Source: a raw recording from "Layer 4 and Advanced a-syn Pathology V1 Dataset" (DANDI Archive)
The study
Alpha-synuclein preformed fibrils (PFFs), which seed Lewy-like aggregates, were injected into mouse primary visual cortex (V1), and neuronal calcium was imaged there in vivo to follow activity in layer 4 (3-6 months after injection) and, in another mouse line, at an advanced stage of pathology.

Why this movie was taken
It is a visual stimulation run (labelled DG, read as drifting gratings; stimulus times not stored) in live Scnn1a-Cre:GCaMP8s mouse 1807, 3 months after injection, V1, 430 µm deep. The file does not say whether this mouse got fibrils or was a control. Two-photon imaging of GCaMP8s, targeted mainly to layer 4 excitatory neurons; it brightens when they fire and does not label aggregates. Left: fluorescence, fixed contrast. Right: same field, dF/F against each pixel's 30th percentile in this clip, 0% (black) to +100% (white); fine speckle is noise, embossed edges are tissue motion. The clip is a 59.6 s excerpt (raw frames 275-874 of 1500, at 10 Hz), 4 averaged per frame, 150 frames about 0.4 s apart, rigidly aligned and smoothed; bleaching not corrected. Scale not recorded; orientation may be rotated or mirrored.

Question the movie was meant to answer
Which cells in the field change in calcium signal during the run, when, and are any changes shared between cells?

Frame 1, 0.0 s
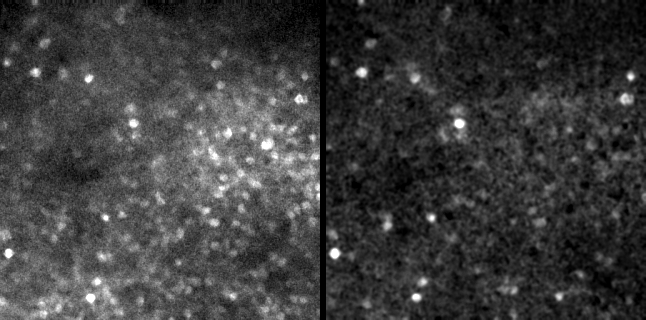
These are mainly layer 4 excitatory neurons of mouse V1, the main cortical recipients of visual input from the thalamus, which they pass on chiefly to layer 2/3. When a neuron spikes, voltage-gated channels admit calcium, GCaMP8s binds it and brightens, and the signal fades as calcium is pumped out or buffered. Drifting gratings normally drive subsets of V1 cells according to orientation, direction and receptive-field position, while recurrent connections, arousal and running can make many cells rise together. PFF-seeded alpha-synuclein could disturb this by altering synapses or excitability, but this mouse's treatment is not given and aggregates are unlabelled, so the run can show activity, not pathology.

At the start, somatic activity is sparse: roughly a dozen scattered somata stand well above their own baselines, several near or beyond +100% dF/F, so they are probably firing now or have just fired. In the densely packed cluster of bright somata, few cells rise above their surroundings in dF/F, so its raw brightness probably reflects expression, resting calcium or better optical access more than current firing. The diffuse signal between cells is already raised across the field, by about 10-20%, most in the cluster and lower field. Active neuropil could do this, but one frame cannot show whether it is an event or a steady level, whether a grating is on, or whether the active cells share a trigger.

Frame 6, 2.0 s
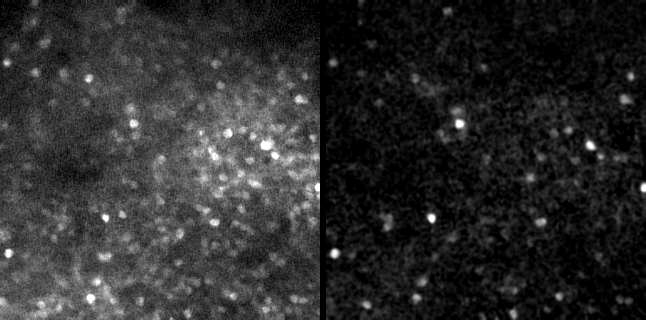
Firing moves from one small set of layer 4 neurons to another, rather than the whole population rising together. In the dense cluster, quiet at the start, one soma jumps to nearly +100% dF/F by 0.4 s and then decays over the next second or so. The large bright soma beside it climbs from about 0.8 s to nearly +100% by 1.6 s, along with a cell at the adjacent field edge. So this bright cell is not merely well labelled. Outside the cluster, one early active neuron fades over about a second, while the mid-field neuron stays high, which suggests repeated firing, since GCaMP8s normally decays faster than that.

The staggered onsets could reflect different preferences for drifting bars or spontaneous firing; without stimulus times I can't choose. The diffuse signal rises slightly at 0.4 s and drops by about 11% across the field between 1.6 and 2.0 s. Dim and bright tissue lose nearly the same fraction, so leaked screen light, which would add equally everywhere, is unlikely; fading neuropil input or a brightness change across the whole field, such as a focus shift, could explain it.

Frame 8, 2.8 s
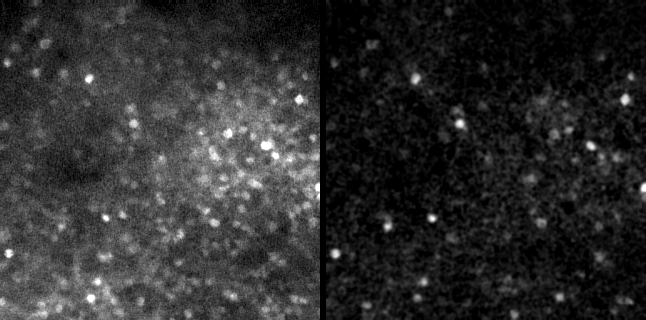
The turnover continues: a few layer 4 neurons begin or step up firing while those active at 2.0 s decline. Three widely separated neurons gain calcium. One in the sparse region far from the dense cluster climbs steadily through 2.4 s, whereas another beyond the cluster near the field edge and a third in the sparse lower region brighten mainly between 2.4 and 2.8 s. The last two therefore share an onset within the 0.4 s sampling, which could mean common visual or recurrent drive, but one near-coincidence may be chance.

Meanwhile the mid-field neuron, another strongly active cell below it and the large bright soma in the cluster dim without reaching baseline. Their decline over 0.8 s is slow for GCaMP8s after a single spike, so they are probably still firing at a lower rate or clearing calcium from a burst. The neuron at the field edge beside the cluster stays high. A faint diffuse rise near the top of the cluster may be local neuropil or out-of-focus cells; there is no field-wide surge.

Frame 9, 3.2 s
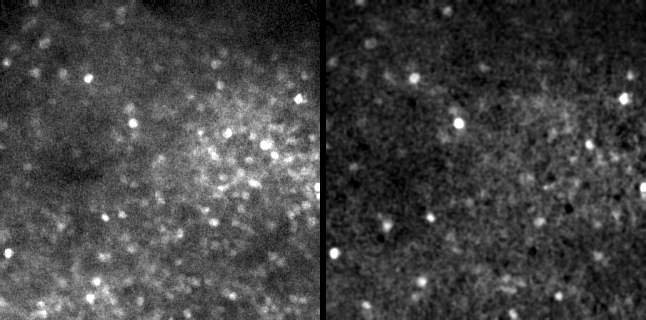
The diffuse signal now brightens by about 14% within 0.4 s across the whole field, while most layer 4 somata only rise in step with it. Neuropil signal pools calcium in many fine dendrites and axons of labelled cells, so shared visual input, recurrent drive or arousal could probably raise it while spiking stays sparse. The gain is nearly the same fraction in the bright cluster, the sparse regions and the dimmest tissue. That is against leaked screen light, which would lift dim tissue most, but it does not separate a common neuropil surge from a brightness change of the whole field; the tissue also shifts slightly, so focus could contribute.

Against this rise, the mid-field neuron climbs back beyond +100% after its dip, by more than the field around it, suggesting renewed firing. The neurons at the far lower edge and beyond the cluster strengthen too, but no more than their surroundings do. In the cluster, the large bright soma holds its contrast and two smaller neighbours lose theirs. A few dark spots stay near or below baseline; some may be silent somata that do not share the surrounding rise.

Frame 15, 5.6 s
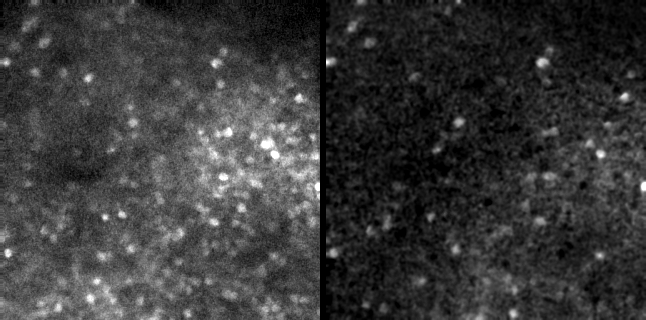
One loose set of layer 4 neurons now gives way to another. The mid-field neuron, the cell at the far lower edge and several others outside the cluster keep their calcium high until about 4.8 s, probably by continued firing, then decline together from 5.2 s and have lost roughly half of it by 5.6 s; one upper neuron starts declining earlier, by 4.4 s. As they fade, a pair of neurons above the cluster and several near the opposite upper edge brighten from about 4.8 s, followed by a few cluster somata by 5.6 s. The neuron at the field edge beside the cluster stays high throughout.

The diffuse signal also drops by about 7% between 4.8 and 5.6 s, though it stays raised in parts of the cluster and lower field. Falling shared input, with drive passing to differently tuned cells, would fit a change of grating, but without stimulus times that is a guess. The fine pattern of the tissue between these cells changes markedly at the same moment, so a focus shift probably helps exchange one set for the other.

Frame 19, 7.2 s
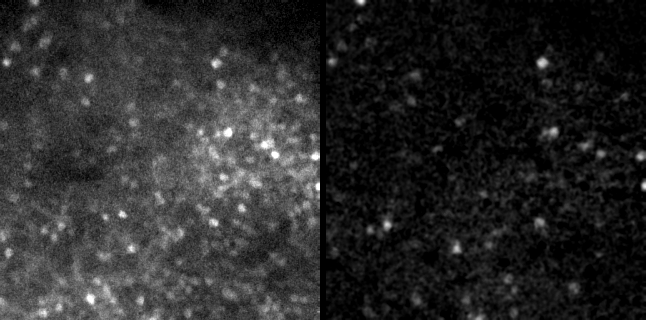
Layer 4 activity becomes sparser: pooled neuropil calcium sinks towards baseline while a few neurons keep firing or start on separate schedules. The neuropil falls mostly between 5.6 and 6.4 s, recovers weakly at 6.8 s and drops again by 7.2 s. Several somata persist through this, notably the larger neuron of the pair above the cluster and one just below the cluster. Their sustained calcium probably reflects repeated spiking, and shows that somatic activity is not simply following the neuropil.

A second neuron at the field edge beside the cluster switches on at 6.0 s and stays high, near its persistently active neighbour. One cluster soma peaks around 6.0-6.4 s and then fades, as another rises from 6.8 s. An upper-edge neuron also brightens by 6.8 s, and one in the lower field only at 7.2 s. These staggered onsets show no common trigger; differing tuning or spontaneous firing could explain them. Cells at the edges are also the most exposed to tissue motion.

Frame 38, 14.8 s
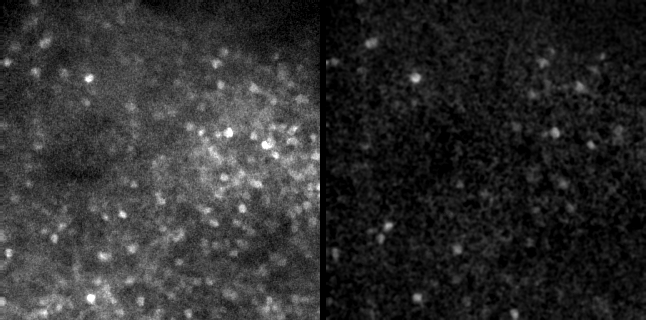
Layer 4 firing continues to rotate among small groups of neurons, now against a few cells that stay active for seconds. The larger neuron of the pair above the cluster is high from 7.2 s, peaks around 11 s and sinks to about a quarter of that by 14.4 s, while a cluster soma and its close neighbour remain raised nearly throughout. Such long elevations probably need repeated spiking, although slow focus drift could prolong or end them.

The diffuse signal jumps by about 17% at 10.8 s across the field, dim tissue included, and falls from 13.6 s. Common neuropil input would do this, as would a brightness change of the whole field. A neuron below the cluster rises with it, well beyond the field's own change, so shared input may contribute to its firing. By 13.2 s, while the diffuse signal is still high, another cluster soma and a lower-field neuron flare together; both peak at 13.6 s as it drops, then fade. By 14.8 s an upper-field neuron brightens abruptly while its neighbour, active earlier, is quiet. Different visual tuning could explain this exchange, as could spontaneous firing.

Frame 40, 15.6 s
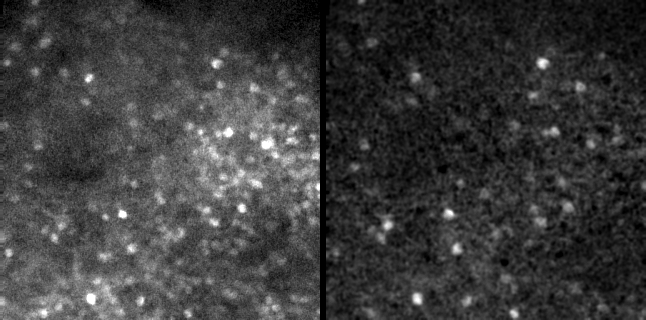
Several widely separated layer 4 neurons now increase firing within less than a second, the clearest shared onset since 2.8 s. By 15.2 s a lower-field neuron has jumped to its peak, while a lower mid-field neuron and the larger cell of the pair above the cluster begin rising; both climb further by 15.6 s, joined by a strengthening neuron near the lower edge and weaker cells below the cluster. The mid-field neuron that was so active at the start rises only weakly. The pair neuron had been sinking before 14.8 s, so this is probably a fresh burst.

The diffuse signal rises alongside by about 8%, somewhat more in the bright cluster and lower field than in dim tissue, consistent with common neuropil input recruiting a selected subset; the strongest somata rise several times more than the field. A new grating could do this, as could arousal or recurrent drive. Recruitment is not global: two upper-field neurons fade and a few dark spots stay below baseline. This opposite change fits different tuning, though a focus shift could contribute to some exchanges.

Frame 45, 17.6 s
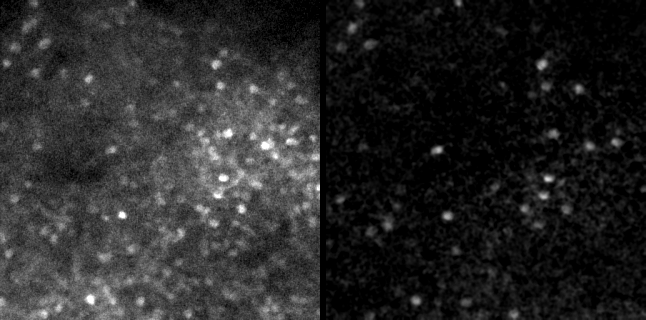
The group of layer 4 neurons recruited near 15.2 s now breaks up, and another begins to replace it. The recruited cells stay high through 16.0-16.4 s, probably by repeated firing. The neuron near the lower edge drops by 16.8 s, as does an upper-field neuron, while the lower-field neuron holds until then and falls steeply by 17.6 s. The lower mid-field neuron and the larger cell of the pair dim more gradually, so a shared onset does not impose a shared end.

At 16.8 s a neuron in the sparse region switches on and stays high to 17.6 s, while several upper-edge cells brighten together. One cluster soma climbs from 16.8 s and a second flares beside it at 17.6 s, showing staggered recruitment. This handover resembles the one near 5 s and would fit a grating change or differing tuning, but upper-edge cells look stretched, and the fine pattern of the tissue changes too, so motion or focus may contribute.

Diffuse signal falls by about 8% at 17.6 s, by the same fraction in dim and bright tissue; neuropil input may be waning, or the whole field may be dimming with focus. The cluster somata brighten against this drop, supporting real firing.

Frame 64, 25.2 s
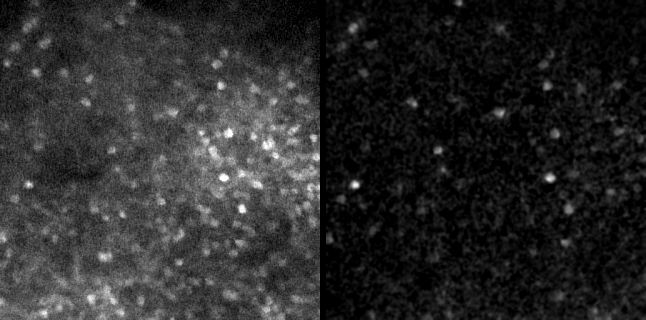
Pooled neuropil calcium now runs mostly low while layer 4 firing shifts to a few neurons in the sparse region, before the cluster is drawn in again. By 18.8 s the two cluster somata that flared at 17.6 s have dimmed; one stays quiet, but the other rises again and remains high from 22.8 to 25.2 s, probably through renewed, repeated firing.

Far from the cluster, one sparse-region edge neuron is active from 18.8 s and its neighbour joins by 20.0 s. They later separate: the first has faded by 25.2 s, while the second remains strong. An upper-edge neuron is brightest at 21.6 s and fades later, so neighbouring cells need not share timing.

At 24.0 s neuropil brightens broadly, mainly in the cluster and lower field, and two neurons below the cluster light up with it. Both remain raised as the neuropil subsides by 25.2 s. Shared visual drive or arousal could recruit them, though a focus change could add to the diffuse rise.

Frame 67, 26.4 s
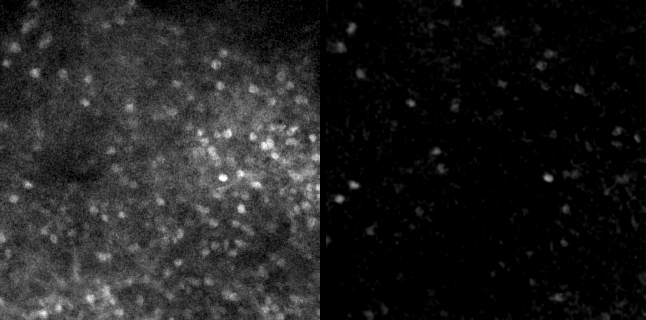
Layer 4 firing narrows to a few persistent neurons as the diffuse background falls. The strongest cluster soma stays the brightest cell of the cluster but drops from about +75% to +47% dF/F between 25.6 and 26.4 s, much of it in step with the field, so continued spiking is still likely. The two neurons below the cluster that lit up at 24.0 s fade mainly by 26.4 s, and an isolated neuron between mid-field and the cluster is nearly at baseline. Signal next to the bright cluster soma rises briefly at 25.6-26.0 s, then weakens.

The two sparse-region edge neighbours partly reverse their earlier difference: the one that had faded brightens by 26.0 s, while its strong partner declines. Another neuron in the upper cluster also rises by 26.0 s. Differing visual tuning or spontaneous firing could explain these opposite changes, though a small tissue shift at the same time may contribute.

The diffuse drop of about 9% includes cell-poor areas but is about twice as large, as a fraction, in bright tissue as in dim. Waning neuropil activity fits this, with a focus change possible. It shows no clear shared onset.

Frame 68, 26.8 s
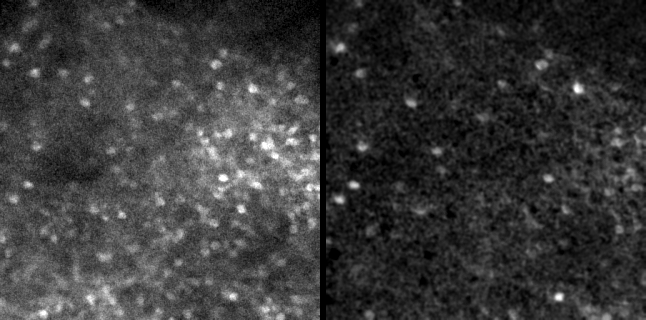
Several widely separated layer 4 neurons step up together within one 0.4 s interval, after the lull at 26.4 s. A neuron at the top of the cluster and one near the lower edge, both only faintly raised before, jump to nearly +80-90% dF/F, while a sparse-region neuron rises from about baseline to near +60%. The larger neuron of the pair above the cluster and several somata at the cluster's outer edge strengthen more weakly. Such near-simultaneous recruitment of distant cells probably reflects shared visual or recurrent drive, perhaps a new grating or an arousal change.

The diffuse signal rises too, by about a fifth, the largest single step so far, and almost equally in dim and bright tissue. Neuropil input could explain this, as could a focus change; leaked screen light would have lifted dim tissue most. The three leading somatic jumps are several times larger than the field's. Recruitment stays selective: the long-active cluster soma gains less than its surroundings, many other cells rise no more than the background, and scattered dark spots remain at or below baseline.

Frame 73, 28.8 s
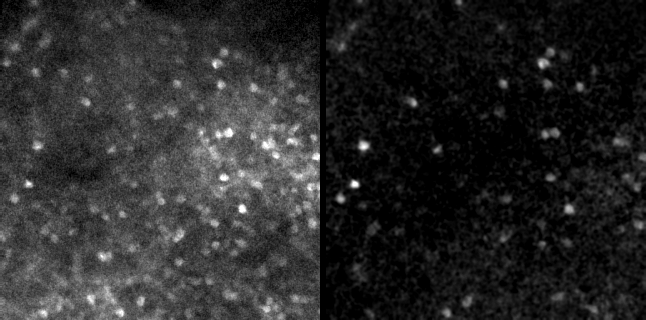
The group recruited at 26.8 s declines over about two seconds, and other layer 4 neurons take over on staggered schedules. The neuron near the lower edge and the one at the top of the cluster fade at similar rates, from nearly +90% dF/F to about +35-45% by 28.8 s. GCaMP8s decays faster than this after a brief burst, so both probably keep firing at a falling rate.

A neuron just below the cluster rises at 27.2 s, peaks at 27.6-28.0 s and then decays slowly. In the sparse region, one neuron climbs to nearly +100% at 28.4 s and stays high alongside a persistently active neighbour. The larger cell of the pair above the cluster remains active, and nearby neurons join it by 28.8 s. Two adjacent cluster somata start about 0.4-0.8 s apart, so proximity does not impose common timing.

Neuropil in the lower field and beside the cluster brightens briefly at 28.0 s. The drop by 28.8 s takes a similar fraction from cell-poor and bright areas, so a focus change may add to waning input; the somata that rise against it are probably truly firing.

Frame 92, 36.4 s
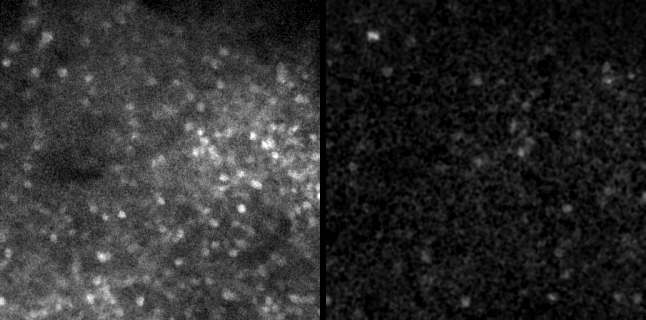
Layer 4 passes through a lull, then a different group fires in the clearest shared onset so far. The larger cell of the pair above the cluster and the two adjacent cluster somata decline gradually and have mostly lost their calcium by 32.8-34.0 s, while the sparse-region neurons drop out one by one from 30.0 s, one returning weakly at 32.4-32.8 s. The diffuse signal is lowest around 31.2-31.6 s, even in cell-poor areas; reduced input may contribute, but some somata look split then, so motion or focus probably does too.

At 33.6 s about ten neurons step up within one 0.4 s interval, well beyond the 10% field rise. They lie mainly in and below the cluster: one at its inner edge, one in its upper part and two adjacent cells near the lower corner, while the neuron just below the cluster, which had been fading, more than doubles. Shared visual or recurrent drive could recruit them, although the fine tissue pattern also shifts somewhat, so motion may help. Most remain raised at 35.2 s and fade by 36.4 s, when an upper-edge neuron also seen at 30.0 s is again the brightest, so individual cells can be recruited repeatedly.

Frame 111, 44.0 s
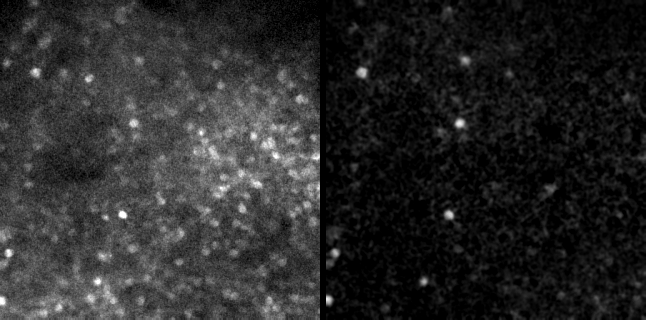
Layer 4 activity passes from a few isolated flares, through a near-silent spell, to a scattered group recruited in steps. A lower-field neuron flares at 36.8-37.2 s, and the upper-edge neuron active at 36.4 s dips, returns to about +80% dF/F at 38.0-38.4 s and fades by 41.2 s. A soma at the cluster's inner edge rises by 38.8 s and stays high at 40.0 s, when a neuron below the cluster peaks. Both have largely faded by 41.6 s, as the diffuse signal falls by a similar fraction in cell-rich and cell-poor areas, so focus may add to any loss of input.

At 43.2 s the mid-field neuron, a lower-field neuron and one at the lower edge jump together to about +70-90%. The lower mid-field neuron follows at 43.6 s, and an upper-field neuron and one above mid-field only at 44.0 s, when the first lower cells are already fading. Shared visual or recurrent drive could start this, but recruitment is spread over 0.8 s. The cluster stays mostly quiet, so it is also selective. Two mid-field neighbours are both modestly raised at 41.6 s, but only one is strong at 44.0 s, which fits different tuning; a small focus shift may exaggerate the exchange.

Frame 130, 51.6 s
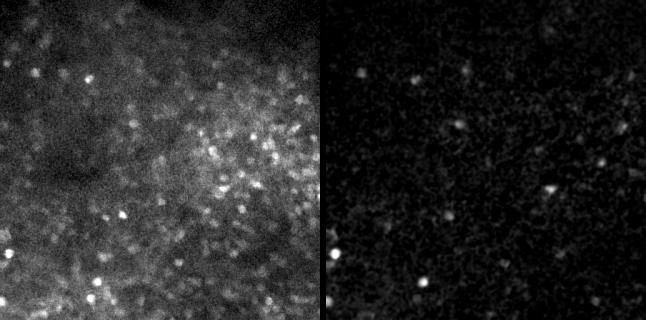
Layer 4 firing passes through short, separate episodes and then returns abruptly to much of the group active at 43.2-44.0 s. The mid-field neuron and the one above it lose most of their calcium by 45.2 s, while a lower-field neuron jumps to about +70% dF/F at 44.8-45.2 s and halves by 46.4 s, probably after a brief burst. An isolated neuron between mid-field and the cluster then rises at 46.4 s, and one just below the cluster at 48.0 s. The lower mid-field neuron stays modestly raised, fluctuating rather than steadily fading, and one cell at the lower corner remains active.

At 51.2 s several neurons step up within one 0.4 s interval: two near the lower edges to about +90%, the mid-field neuron to +63% and a soma at the cluster's lower edge from near baseline to +77%, with weaker upper-field cells. Most are still raised at 51.6 s. A repeated stimulus or recurrent ensemble could re-recruit them, but the tissue returning to the same focal plane would bring back the same cells too.

The diffuse signal collapses by about 17% from 49.2 to 50.4 s and recovers at 51.2 s by the same fraction in dim and bright tissue, so neither change can be read as neuropil activity alone.

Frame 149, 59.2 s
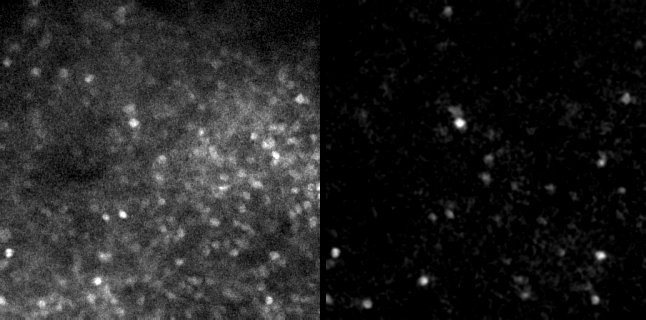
Layer 4 firing ends the clip with a few cells bursting repeatedly while others turn over around them. The mid-field neuron dips at 54.0 s, starts back at 54.8 s and is beyond +100% dF/F at 55.2 s, sinks by 58.0 s and jumps again at 58.8 s, too variable for one slow decay. A lower-edge neuron dips and rebounds over the same 54.8-55.2 s, and the soma at the cluster's lower edge jumps at 55.2 s but then fades. Shared visual or recurrent drive could align the rebound without setting later firing. The diffuse signal rises by about 17% at 55.2 s too, equally in cell-poor areas, so focus may add to it, though the largest somatic jump is far greater.

The isolated neuron between mid-field and cluster peaks at 58.0-58.4 s as the diffuse signal collapses, favouring real firing; its neighbour strengthens as it fades. At 58.8 s the mid-field and lower-edge neurons rise together again, and a lower-field neuron below the cluster more than doubles; the field gains about 13%, so part of this step is common to all tissue. All three remain high at 59.2 s. The two upper-field cells have gone quiet. Overall, recruitment is selective and repeated, but its trigger remains unknown.

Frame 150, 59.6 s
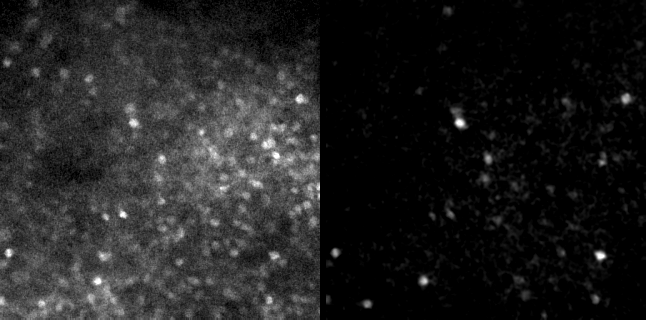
Layer 4 changes little in this last 0.4 s: the same scattered neurons hold most of the calcium and no new group is recruited. The mid-field neuron stays close to its level at 59.2 s, and the lower-field neuron below the cluster still climbs, to about +90% dF/F, so they are probably still firing, although over one interval a steady bright cell could also be clearing a burst slowly.

Around them, the neuron beyond the cluster near the field edge brightens, as does one of the two neighbours between mid-field and the cluster, while the other changes little. Several lower-edge neurons and one at the upper edge dim. These opposite changes continue the selective turnover seen throughout, but most are small enough for noise or a slight focus shift to contribute. The diffuse signal stays low, so there is no sign of a shared surge. Without stimulus times, visual drive still cannot be separated from spontaneous or arousal-linked firing.

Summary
Layer 4 excitatory neurons of V1 receive thalamic input and relay it mainly to layer 2/3; GCaMP8s brightens as their spikes admit calcium. Throughout this minute, somatic activity was sparse and kept moving between small groups of cells. About a dozen neurons were active at 0.0 s, and many of them faded together after 4.8 s as others brightened. Distant neurons stepped up together near 15.2-15.6 s and at 26.8 s, then dropped out at different times. After a lull around 31 s, about ten neurons stepped up at 33.6 s, mainly in and below the cluster. A scattered group rose in steps over 43.2-44.0 s, and much of it returned within one interval at 51.2 s. The mid-field neuron rebounded at 55.2 s and again at 58.8 s, probably through repeated bursts. Sustained signals lasting seconds probably needed repeated spiking, but slow focus drift could prolong them. The diffuse signal also jumped repeatedly by 10-20% across the field, often by nearly the same fraction in dim and bright tissue, which fits shared neuropil calcium or a whole-field brightness change better than leaked screen light.

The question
The movie answers this partly. It shows clearly that selected neurons change at different times: compare the mid-field neuron at 0.0, 25.2 and 59.6 s, the cluster soma bright at 25.2 s, and the upper-edge neuron at 36.4 s. Some changes are shared, best at 33.6 s, when more cells rose together beyond the field's own change than random timing would give, and also at 15.2-15.6, 26.8 and 51.2 s. The 43.2-44.0 s group was recruited over 0.8 s rather than at once. The 0.4 s sampling cannot establish exact synchrony, and a neuron active for most of the clip would look flat against its own 30th percentile. Focus is the main rival: the fine pattern of tissue between the tracked cells changes when the active set changes, most around 4.8, 18 and 27 s, although dim unmarked cells could add to that. Without stimulus times or treatment, the movie cannot link these events to gratings or to alpha-synuclein.

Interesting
The mid-field neuron and several distant cells bright at 0.0 s are bright again from 51.2 s but mostly quiet at 25.2 and 36.4 s. This could be a returning ensemble or repeated grating; confidence is low to moderate, because the tissue pattern between cells also drifts away from its starting state by about 28 s and partly returns by 52 s. In a run from the same mouse at 300 µm, that pattern is steadier and cell signals lose their self-similarity in about 0.8 s rather than 3 s. Align the full run to stimulus times and axial brain motion, and test pairwise correlations against shuffled data.

From 3.2 to 5.6 s, some dark spots sit on labelled somata that become active later, such as the one just below the cluster. The simplest reading is that these cells are silent while the signal around them rises; inhibition is possible but not needed, and a focal shift could hide them. Record with a calcium-independent red marker, then silence local interneurons.

The diffuse signal is about 18% lower at 59.6 s than at 0.0 s. Most of that fall happens in the first 8 s, and its low points stay nearly level after 14 s, so steady bleaching is a poor explanation. Arousal, adaptation or a focus shift early in the clip could lower it. Track pupil and running, and compare with the red marker.

